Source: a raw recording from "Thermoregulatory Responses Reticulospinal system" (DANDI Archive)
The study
The authors image hindbrain and midbrain of head-fixed, tail-free larval zebrafish during laser warming, asking how neurons encode temperature and swimming. Reticulospinal neurons, which carry motor commands to the spinal cord, are backfilled with Texas Red dextran.

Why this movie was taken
It is one plane (16 of 30) from one of several fish, not chosen for what it shows. The larva is 6 days old, mitfa -/-; elavl3-H2B:GCaMP6s +/-. Two-photon, horizontal plane, tail end up. Left: green is nuclear GCaMP6s, brightening slowly with calcium; magenta is a still red-channel mean (backfilled cells and axons plus background speckle), so it cannot change. Right: GCaMP6s rise above each pixel's 30th percentile, scaled by photon noise. Clip 0–490.3 s, 168 frames about 2.9 s apart, each averaging 7 raw frames; pixels 1.04 µm. Temperature starts near 22.4 °C, first reaches 27.7 °C at about 80 s, then wanders between about 25.5 and 28.5 °C (highest near 260 s, later low near 417 s). Tail movements detected at or within: 29–33, 71, 77, 94, 138–145, 162–163, 192, 240–255, 277–291, 306, 320, 328–331, 344–353, 369–390, 438–448, 481–482 s; weak ones may be missed. No motion or bleaching correction was added; focus drift or movement can mimic brightness changes, and fine flicker is photon noise.

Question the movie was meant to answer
Does nuclear calcium signal in this plane vary with temperature, with tail movements, with both or with neither, and where?

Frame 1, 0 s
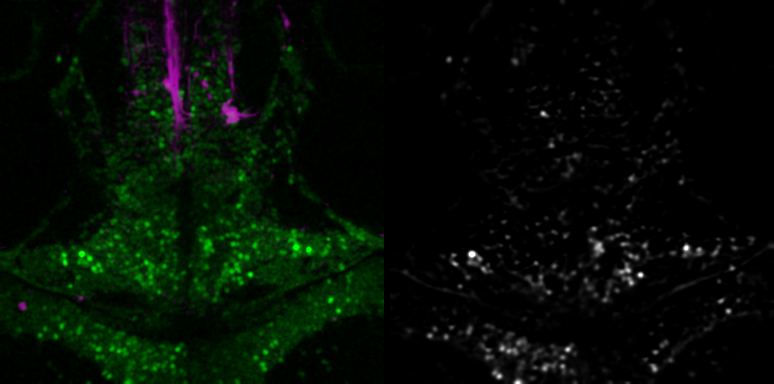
In this larva, temperature signals must be turned into swimming. Work in other larval zebrafish shows that trigeminal sensory neurons carry heat information into the hindbrain, where some cells are excited by warmth and others by cooling. Reticulospinal neurons then relay motor commands to the spinal cord. The Texas Red backfill shows part of this output: axons running tailward close to the midline, and one large cell body with a lateral dendrite, probably an identified reticulospinal neuron. Headward, packed neuronal nuclei fill both sides of the rostral hindbrain, and a curved, nucleus-poor band probably marks the border with the midbrain. Nuclear GCaMP6s reports calcium slowly, so it follows sustained activity better than single spikes or brief bouts. Laser warming will test whether these cells follow heat, tail movement or both.

The fish is now cool, near 22.4 °C, with no tail movement detected. Even so, many nuclei are already above their own low baseline, mainly clusters in the presumed midbrain, more on one side, and scattered rostral hindbrain cells near the midline and in the lateral wings. Little stands out around the backfilled cells. These neurons could be cool-active or spontaneously active, but a response to the scanning light or uncorrected bleaching would also raise the starting signal.

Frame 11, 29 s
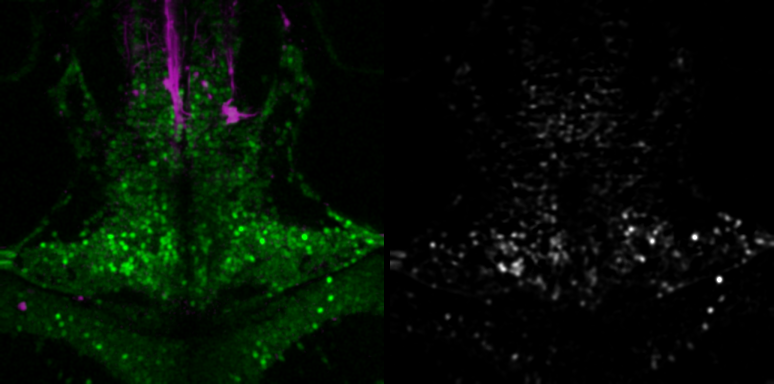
The midbrain neurons active at the start fall quiet within about 6-9 s and stay dim, while the rostral hindbrain keeps firing in changing groups. So early and selective a loss suggests a brief response to scan onset, perhaps in visual tectal cells, more than general bleaching. Two other larvae in this study also start bright and fade over their first 10-15 s, which supports that reading, but the brain also slides about 2 µm along the body axis by 26 s, so early settling remains possible. A few midbrain cells near the border, on the side of the large backfilled neuron, instead brighten by about 6 s and stay bright, so their activity precedes the tail movement.

In the rostral hindbrain, a patch near the midline on the opposite side is strong at 6–9 s, then more lateral cells there brighten by 23 s, before any detected movement. This is probably ongoing activity or early warming.

At 29 s, as the tail movement begins, nuclei rise on both sides, including the previously quiet caudal hindbrain. The slow slide of the tissue does not jump here, so this first rise is probably real recruitment, by motor drive, arousal or sensory feedback; a small change of depth cannot be excluded.

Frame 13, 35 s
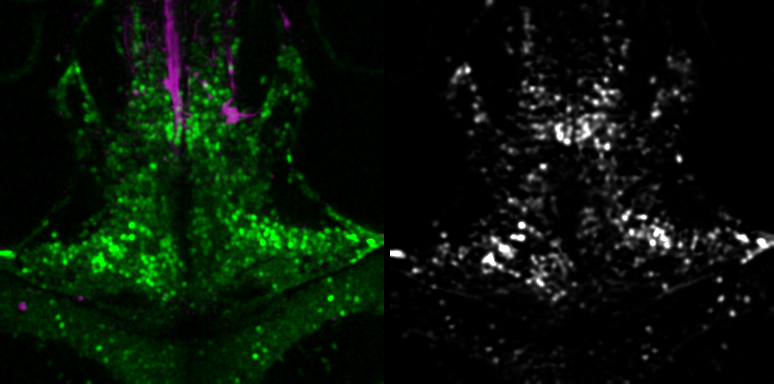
The hindbrain probably enters a movement-related active state: nuclei on both sides brighten during the 29–33 s tail movements and are brighter still at 35 s, just after they end. By 32 s the rise appears in paired caudal columns and both rostral hindbrain clusters. By 35 s, a midline group level with the large backfilled cell is among the strongest. A peak after movement suits slow nuclear GCaMP6s, and so abrupt a rise fits swimming, or the arousal and sensory feedback that accompany it, better than gradual warming alone. These midline neurons could belong to a premotor network, but Texas Red cannot show whether the backfilled cells themselves fired.

A small change of focal plane remains a serious alternative: the outer tissue edges brighten too, and in the midbrain the few cells active before the movement fade while neighbours appear. A decay over the coming frames, with the nuclei staying in place, would favour calcium; a lasting new pattern would favour displacement.

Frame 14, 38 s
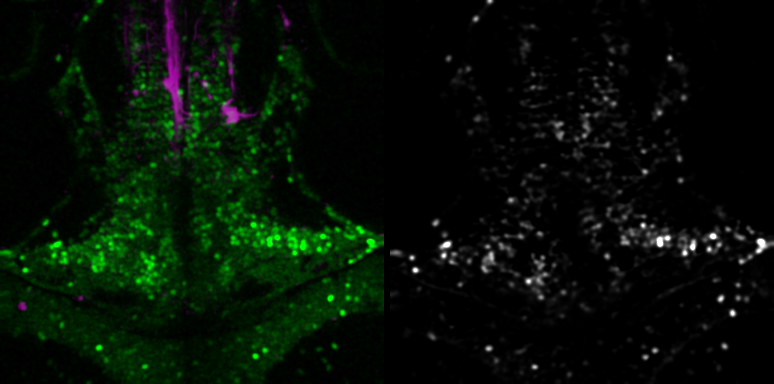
The brain moves back toward its earlier position here, so this sudden quietening mixes falling calcium with displacement. It had jumped by about 1.4 µm along the body axis at 35 s and recovers half of that by 38 s, and some midbrain nuclei are slightly displaced, although no tail movement was detected. The caudal hindbrain, including the midline group beside the large backfilled cell, loses about two thirds of its rise in under 3 s, and the rostral hindbrain about half. Nuclear GCaMP6s decays with a time of about 3.5-4.1 s in zebrafish [PMC8154985], so calcium alone could account for a fall of 50-57%. The rostral drop fits that, while the caudal drop is only somewhat faster.

The active state at 35 s therefore stands as a movement-related rise, but displacement probably inflated it. Lateral rostral hindbrain neurons on the large backfilled cell's side remain bright, but the brightest nuclei are partly different ones, so even this activity cannot be firmly assigned to the same cells.

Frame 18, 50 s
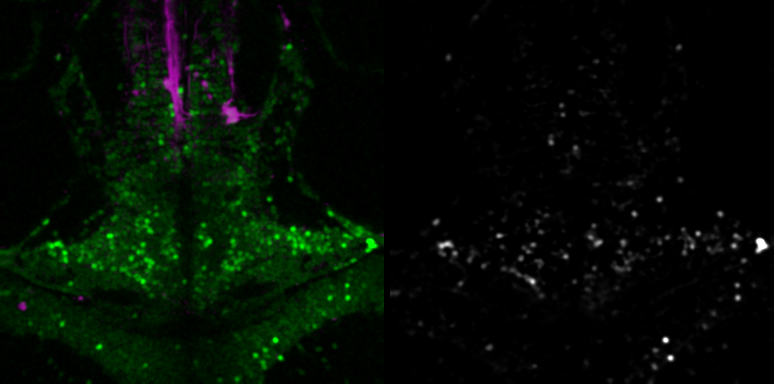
The hindbrain settles into a quieter state between tail movements, and some of this now looks like genuine calcium decay. In the lateral rostral hindbrain on the large backfilled cell's side, two strong nuclei at 38 s hold their positions, stay bright at 41 s and are dim by 50 s, a pace suited to nuclear GCaMP6s. This softens my earlier claim that activity there could not be assigned to the same cells. The pattern at 44 s differs briefly, with neighbouring nuclei bright for one frame, so small focus shifts probably continue.

The caudal hindbrain, including the midline group, keeps fading to near baseline by 44 s. Other cells do not follow: near-midline rostral nuclei on the backfilled side emerge at 44 s and persist, and a cluster at that side's lateral tip remains strong. With no movement detected, these could be spontaneous or early warming responses, though the tip's edge position makes displacement possible. Two midbrain nuclei brighten only at 50 s.

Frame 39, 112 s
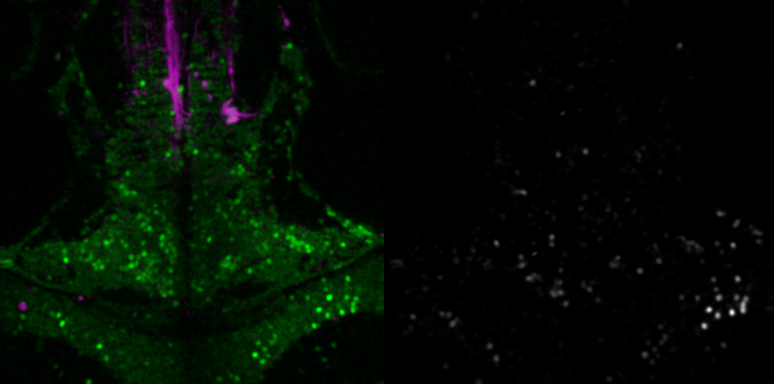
A distributed hindbrain group becomes active as the fish warms and makes the 71 and 77 s tail movements, then relaxes as it cools slightly. Level with the large backfilled cell, a compact pair of near-midline nuclei, one group on each side, starts to brighten at 61-64 s as temperature passes about 26.5 °C, before the first movement. The pair reaches about four times its low level by 70-82 s, stays high through 97 s and is back at baseline by 108-112 s, as the fish cools from 27.7 to 26.6 °C. The nuclei hold their positions throughout, so this is a good candidate for a warm-active group, although swimming falls in the same period and the brain also slides slowly as it warms.

Near-midline rostral hindbrain nuclei also brighten on both sides, most strongly opposite the large backfilled cell. They rise steeply at 67-73 s and fade by 105-112 s, so movement and warmth could both drive them. The single movement at 94 s brings only a small further rise.

Lateral hindbrain clusters bright at 50–70 s dim during warming, making them candidates for cool-active cells, or for slow drift at the tissue edge. Midbrain neurons on the backfilled side brighten by 82 s, and a partly different set dominates at 112 s with no movement detected then, so warmth, visual or spontaneous activity could drive them.

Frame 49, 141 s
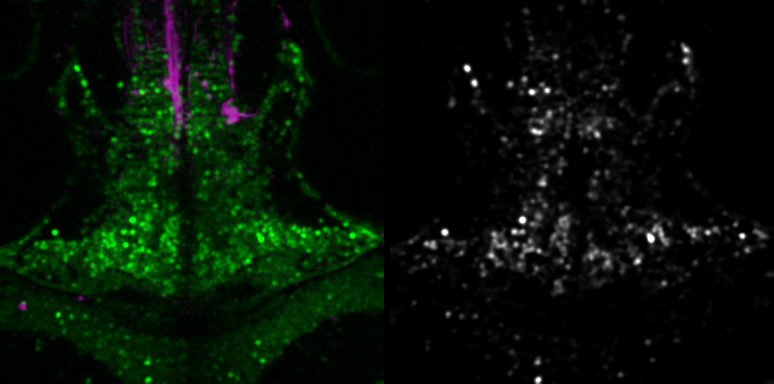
The hindbrain enters a broad active state during the 138-145 s tail movements. Between 135 and 141 s, nuclei brighten on both sides, in the rostral hindbrain, in paired groups near the level of the large backfilled cell, and in thin lateral strips beside the caudal hindbrain, possibly cranial ganglia. The midbrain stays mostly dim, so this looks like a hindbrain event, as expected from motor drive, arousal or sensory feedback from the tail. Its resemblance to the 35 s pattern supports a link with swimming, but movement could recreate the same displacement, so slow decay in the same nuclei is still needed as proof.

Before this, a near-midline rostral patch opposite the backfilled cell brightens at 120 s, dims by 126 s, and returns at 135 s with a second cluster. It could be preparatory, but the 120 s episode precedes no detected movement, and focus shifts could contribute.

The midbrain group prominent at 112 s fades strongly by 117 s and is nearly quiet by 126 s, suggesting transient activity rather than sustained warmth coding.

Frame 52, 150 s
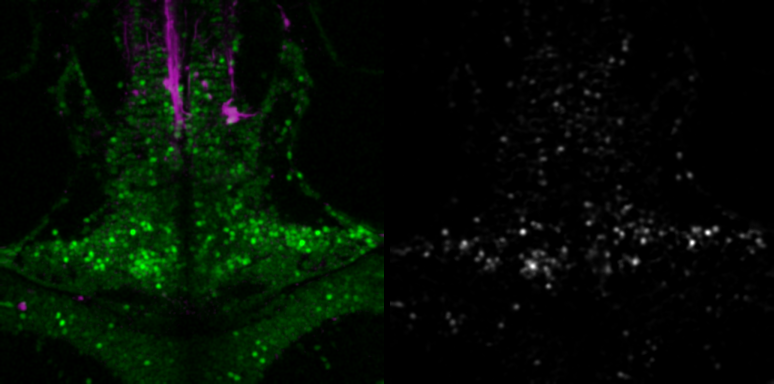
The active state ends soon after the last of the 138-145 s tail movements, at a pace that calcium can largely explain. In the rostral hindbrain opposite the large backfilled cell, a few compact near-midline nuclei hold their positions from 141 to 147 s, then mostly dim by 150 s. A nucleus on the backfilled side peaks at 144 s and fades over the next two frames. These are good candidates for movement-related calcium, whether from motor drive, arousal or sensory feedback.

The caudal hindbrain, including the midline group level with the backfilled cell, dips at 144 s, returns at 147 s after further movements at 144 and 145 s, and loses about 60% of its rise by 150 s. Nuclear GCaMP6s decaying in 3.5-4.1 s [PMC8154985] would lose 50-57%, so little displacement is needed. The lateral strips beside the caudal hindbrain lose roughly half of their rise at 144 s, hold to 147 s and reach baseline by about 150 s, much as the brain does, so cranial ganglia remain a possible source, with some displacement likely.

Meanwhile, a rostral patch near the midline opposite the backfilled cell becomes the strongest at 150 s, after detected movement stops. It may reflect a delayed response, spontaneous activity or a shifted plane.

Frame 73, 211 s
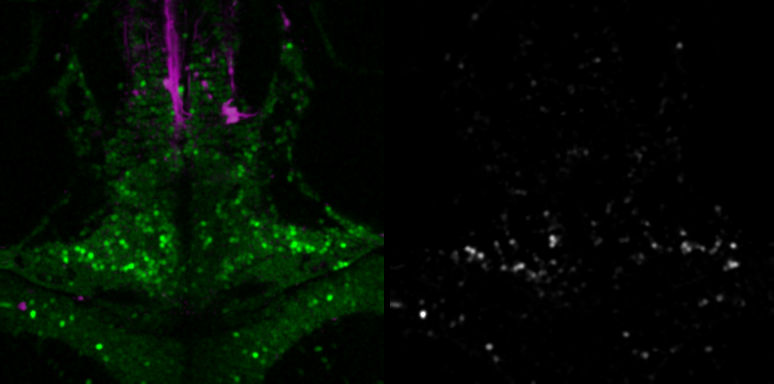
The hindbrain responds on both sides to two further movement episodes, while compact midbrain groups fire on their own schedule. Rostral and caudal nuclei brighten together at 164 s, after the 162-163 s movements, and again at 194 s, after the single movement at 192 s. Each rise peaks within one frame and fades over the next few; at 194 s nearly all caudal nuclei keep their arrangement, so movement-related calcium from motor drive, arousal or feedback is the best reading. By 211 s the caudal hindbrain is nearly quiet, while rostral clusters on both sides remain active without detected movement, so swimming alone does not explain them.

Two midbrain groups fire in turn, one on each side. Opposite the large backfilled cell, a lateral cluster is bright at 170 s and mostly dim by 182 s, when a denser group has lit up nearer the midline on the backfilled side; that group has largely faded by 191 s. Such local, one-sided rises, without matching change around them, fit calcium better than displacement and resemble the spontaneous assemblies known in larval tectum. One lateral midbrain nucleus opposite the backfilled cell, dark until 167 s, turns on between 170 and 176 s and stays bright to 211 s.

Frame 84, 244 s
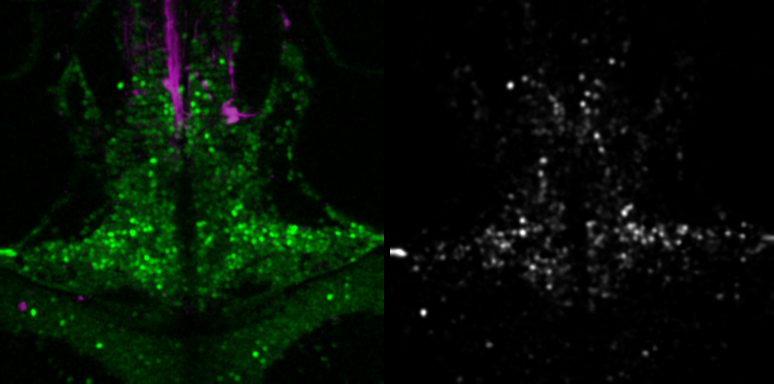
The hindbrain enters another broad active state as the 240-255 s tail movements begin. By 244 s, compact nuclei on both sides of the midline light up beside and tailward of the large backfilled cell, and both rostral clusters are strong. The caudal columns were faint at 238 s, so their timing fits premotor drive, arousal or feedback. Most midbrain neurons stay dim, and one persistent lateral nucleus holds its place.

The rostral rise is harder to read. Its clusters quieten by 223 s, smear at 229 s and return at 232 s, before detected movement. Near-midline and more lateral nuclei opposite the backfilled cell reappear roughly where they were bright at 211 s, so the tissue may have left focus and returned, perhaps during a missed weak movement. Warming or premotor build-up remain possible, but the bright lateral tip at 244 s suggests displacement persists.

Separately, midbrain neurons on the backfilled side fire together at 217 s and mostly quieten by 223 s, again one-sided and without detected movement, supporting a spontaneous assembly.

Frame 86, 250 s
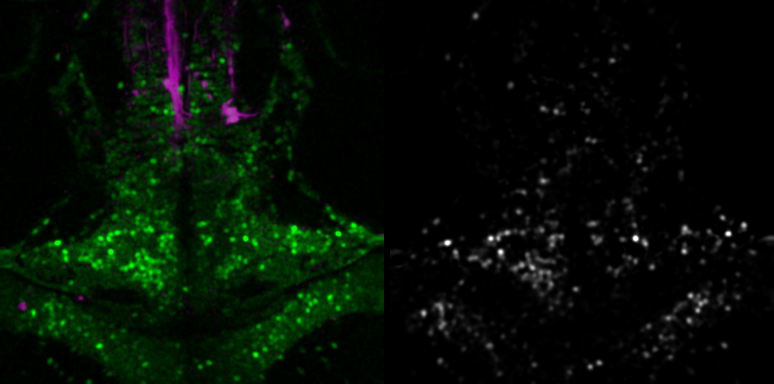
Midbrain neurons now become active on both sides during a pause between tail movements, which are detected at 240-242 s and not again until 253 s, as the fish nears its warmest point. A lateral group opposite the large backfilled cell brightens first, at 247 s, and by 250 s a broader group on the backfilled side has joined. Several nuclei already visible there keep their positions, and the rise builds over two frames, which favours calcium over displacement. Unlike the earlier one-sided assemblies, this could reflect shared warmth, arousal or delayed swimming feedback, although earlier movements brought no such response.

The caudal columns lose about two thirds of their rise by 247 s. Since the tail is then still, this fits recruitment ending with the bout, only slightly faster than nuclear calcium should fall [PMC8154985]. The compact near-midline groups level with the large backfilled cell stay raised. Rostral hindbrain texture on the backfilled side also changes, with nucleus-poor patches appearing, so the plane probably shifted and may have contributed to the midbrain rise. Still, a few near-midline nuclei there persist, and the opposite rostral cluster stays strong, consistent with continuing hindbrain activity.

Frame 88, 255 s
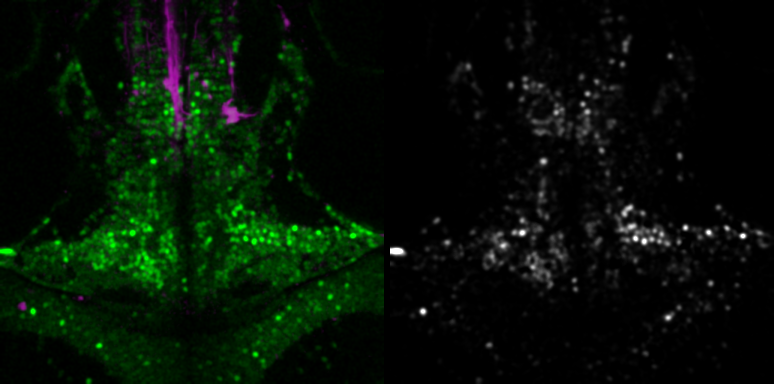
The hindbrain returns to its movement-associated pattern as the tail moves again at 253 and 255 s. The caudal groups beside the large backfilled cell begin to reappear at 252 s and are strong on both sides by 255 s, as are the lateral strips, so renewed motor drive, arousal or feedback is the simplest reading. The midbrain fades on both sides over the same two frames, losing roughly 40% of its rise in the first, a pace calcium allows. The exchange between regions and a flare at the opposite lateral tip suggest that some displacement contributes, so a shared midbrain response at 250 s remains uncertain. One lateral midbrain nucleus stays bright throughout, so it is better evidence of sustained activity.

On the backfilled side, a compact rostral hindbrain cluster lights up mainly at 255 s. It could be recruited by swimming or heat, but needs to persist and fade slowly to show this. Opposite it, near-midline cells stay active through both frames, consistent with continuing hindbrain activity.

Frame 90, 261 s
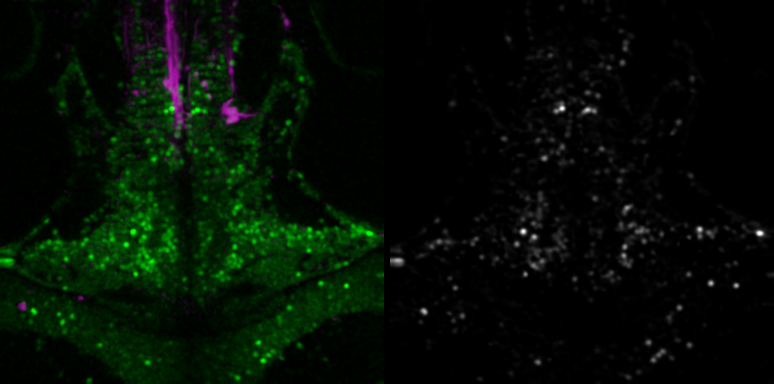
The broad hindbrain pattern recedes after swimming, but a few matched neurons on both sides of the midline stay active as the fish reaches its warmest point. Level with the large backfilled cell, two compact groups already visible at 255 s hold their positions at about four times their low level through 261 s, while neighbouring caudal nuclei fade. They sit where the pair was bright at 70-97 s, when the fish was also warm, and silent at 112 and 200-235 s, when it was cooler. Warmth is therefore a leading explanation, though swimming preceded this rise too, and a post-swim arousal or premotor signal remains possible.

The rostral cluster on the backfilled side, which I said needed to persist, dims stepwise instead and is largely gone by 261 s. That pace could be calcium decay, but the row of nuclei itself becomes less distinct, and midbrain nuclei on that side reappear as the caudal columns fade, repeating the exchange seen at 250 s. Displacement therefore probably contributes. Opposite, one near-midline rostral nucleus remains strong throughout and a neighbour brightens, consistent with continuing local activity.

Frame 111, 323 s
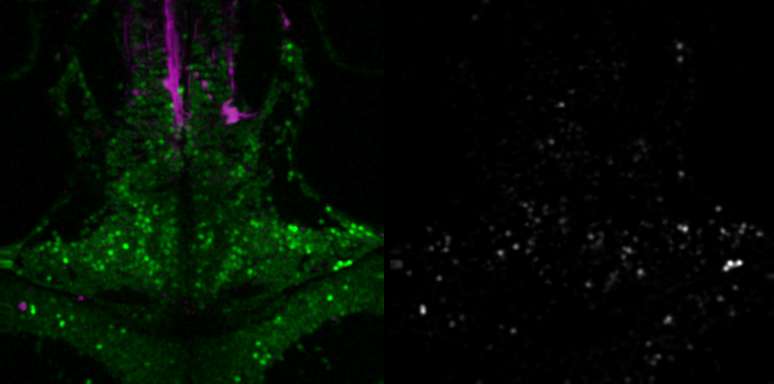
Different hindbrain groups now separate in time, as expected if they carry different signals. The two compact groups level with the large backfilled cell stay more than twice their low level to about 287 s, then decline step by step to baseline by about 311 s as the fish cools from 28 to 26.5 °C. They ignore the movements at 306 and 320 s, which strengthens a warm-active reading.

A row of midline nuclei just headward of them instead follows swimming: it rises through 284-293 s, during the 277-291 s movements, dips at 296 s, peaks at 305-308 s with the 306 s movement and is near baseline by 317 s. That movement also brings a broad, two-sided hindbrain rise at 308 s, in nuclei that keep their arrangement, as does a large nucleus at the lateral edge of the caudal hindbrain. The rise halves within about one frame and is mostly gone by 314 s, fast but in step with the movement, so motor drive, arousal or feedback fits. The 320 s movement brings no comparable rise, so not every detected movement recruits these cells.

Midbrain neurons on the backfilled side brighten by 270 s, before detected movement, and mostly quieten by 302 s. At 323 s a tight lateral group near the midbrain border lights up instead, perhaps spontaneously or through edge displacement.

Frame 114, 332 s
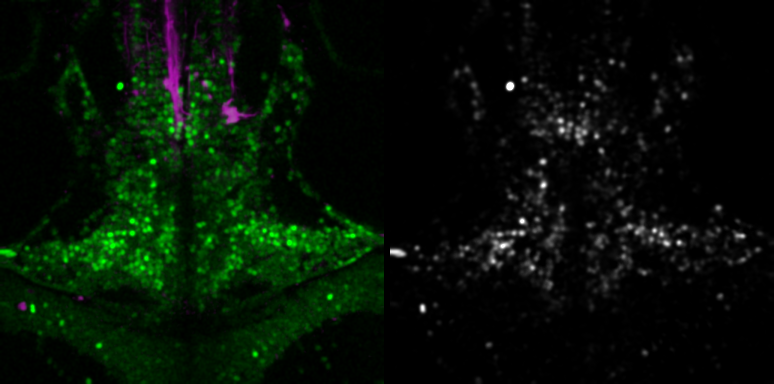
The hindbrain enters its broad, two-sided active state again, this time in step with the 328-331 s tail movements: it is quiet at 326 s, begins to brighten at 329 s and is much stronger at 332 s. No rise precedes the movement, so motor drive, arousal or sensory feedback fits better than gradual warming. Good calcium evidence comes from the rostral hindbrain opposite the large backfilled cell, where one near-midline nucleus appears at 329 s and stays in place at 332 s, and a short row of nuclei farther headward strengthens in position.

A large round nucleus at the lateral edge of the caudal hindbrain also turns on sharply at 332 s. It lit up in the same place around the movements near 71-77, 138-145, 192, 240-255 and 306 s, so it is probably a neuron that is active with swimming, not debris swept into view. Displacement may still contribute, since the opposite lateral tip flares and the lateral group near the midbrain border, bright at 326 s, vanishes by 332 s. The midline group is elongated at 329 s and partly different at 332 s, so its recruitment is less certain. One lateral midbrain nucleus stays bright throughout.

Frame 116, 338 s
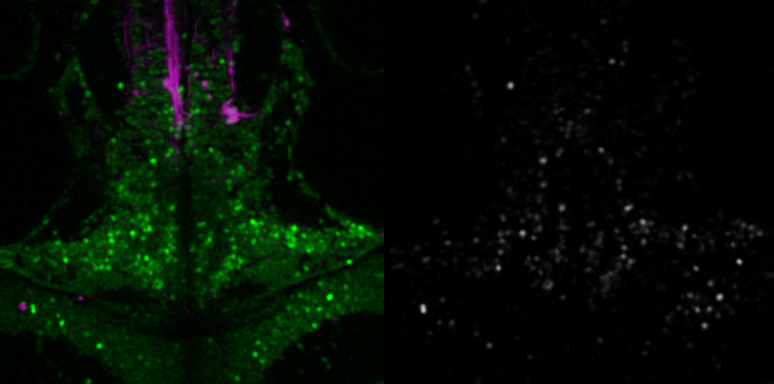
The hindbrain leaves its active state soon after the 328-331 s tail movements, at a pace that suits calcium. By 335 s the caudal hindbrain has lost about 55% of its rise and the rostral hindbrain about 40%, close to what nuclear GCaMP6s decaying in 3.5-4.1 s [PMC8154985] should lose in one frame. The midline group level with the large backfilled cell, the lateral tip flare and the lateral strips fall with them, so the edge changes could include some settling of the tissue. The large nucleus at the lateral edge is still strong at 335 s, halves by 338 s and continues down, a smooth decay in place that supports a movement-related neuron.

Two near-midline nuclei opposite the backfilled cell also hold their positions and dim progressively through 338 s. They are good candidates for movement-related calcium from motor drive, arousal or feedback. Both rostral clusters also fade over two frames, but change texture.

Midbrain nuclei on the backfilled side appear at 335 s and persist as the caudal groups fade. They could be a one-sided spontaneous assembly, but this exchange also occurred at 250 and 261 s, so a plane shift is also possible.

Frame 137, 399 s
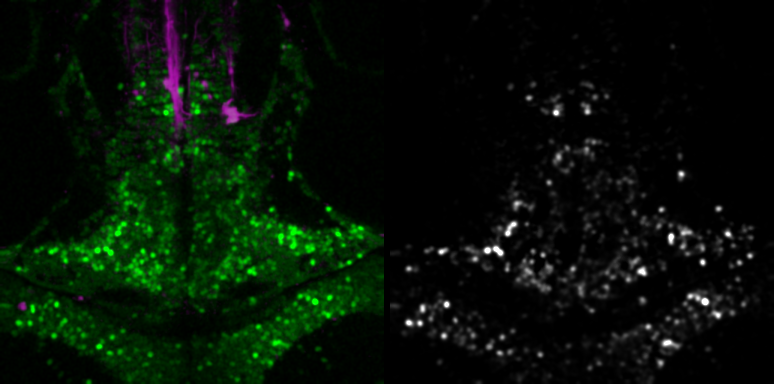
Two hindbrain groups respond before a wider change at 399 s. Level with the large backfilled cell, the compact near-midline pair brightens from 349 s as the fish warms to about 28 °C and swims, stays well above baseline through the 369-390 s movements, and is still bright at 399 s although temperature has begun to fall. A midline row just headward of it strengthens at 370-384 s, then weakens by 399 s, fitting movement-related calcium from motor drive, arousal or feedback. A lateral rostral nucleus on the backfilled side stays bright from 358 to 388 s. Near 370 s a dense midbrain group fires on that side alone and is quiet by 379 s. About half or more of its nuclei also fired at 182 s, so it looks like a recurring assembly.

From 393 s, after the last detected movements, midbrain nuclei on both sides brighten frame by frame, and by 399 s both rostral hindbrain clusters are bright with them. Falling temperature could recruit cool-active neurons, and the stepwise rise suits calcium. The brain also slides by about 0.7 µm and the surrounding texture changes: the lateral strips fade and ring-like texture appears at the midline. A change of depth therefore contributes, and persistence at this plane would not by itself prove a response to cooling.

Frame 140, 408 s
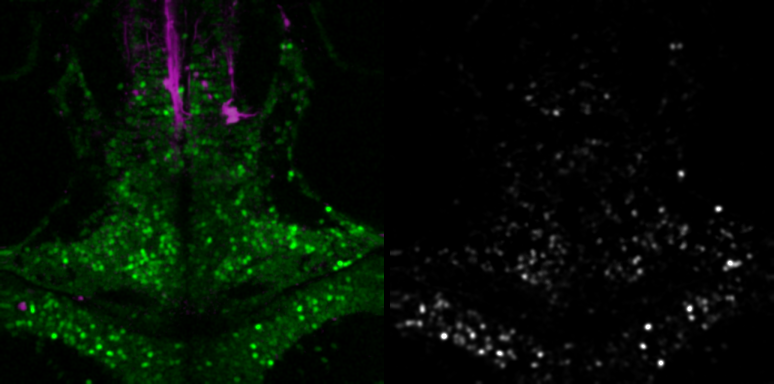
The hindbrain quietens while both sides of the midbrain stay active, with no tail movement detected and the fish cooling toward its low near 417 s. The paired groups beside the large backfilled cell are still strong at 402 s and fade in place through 405 and 408 s, while the lateral rostral cluster opposite it weakens over the same frames. Fading as the fish cools argues against the cool-active reading I offered for the hindbrain at 399 s, and for the pair it fits a warm-active or swim-related signal that lags behind. The midline ring-like texture fades as well, so the plane is probably settling in steps and contributes.

The midbrain is more interesting. On the backfilled side, diffuse lateral texture gives way to a few compact nuclei that emerge at 402 s and hold their positions through 408 s; opposite, a medial row also persists. These could be cool-active or spontaneously active neurons. However, they emerge as the hindbrain groups fade, the exchange seen after earlier shifts, so new cells entering focus remain possible.

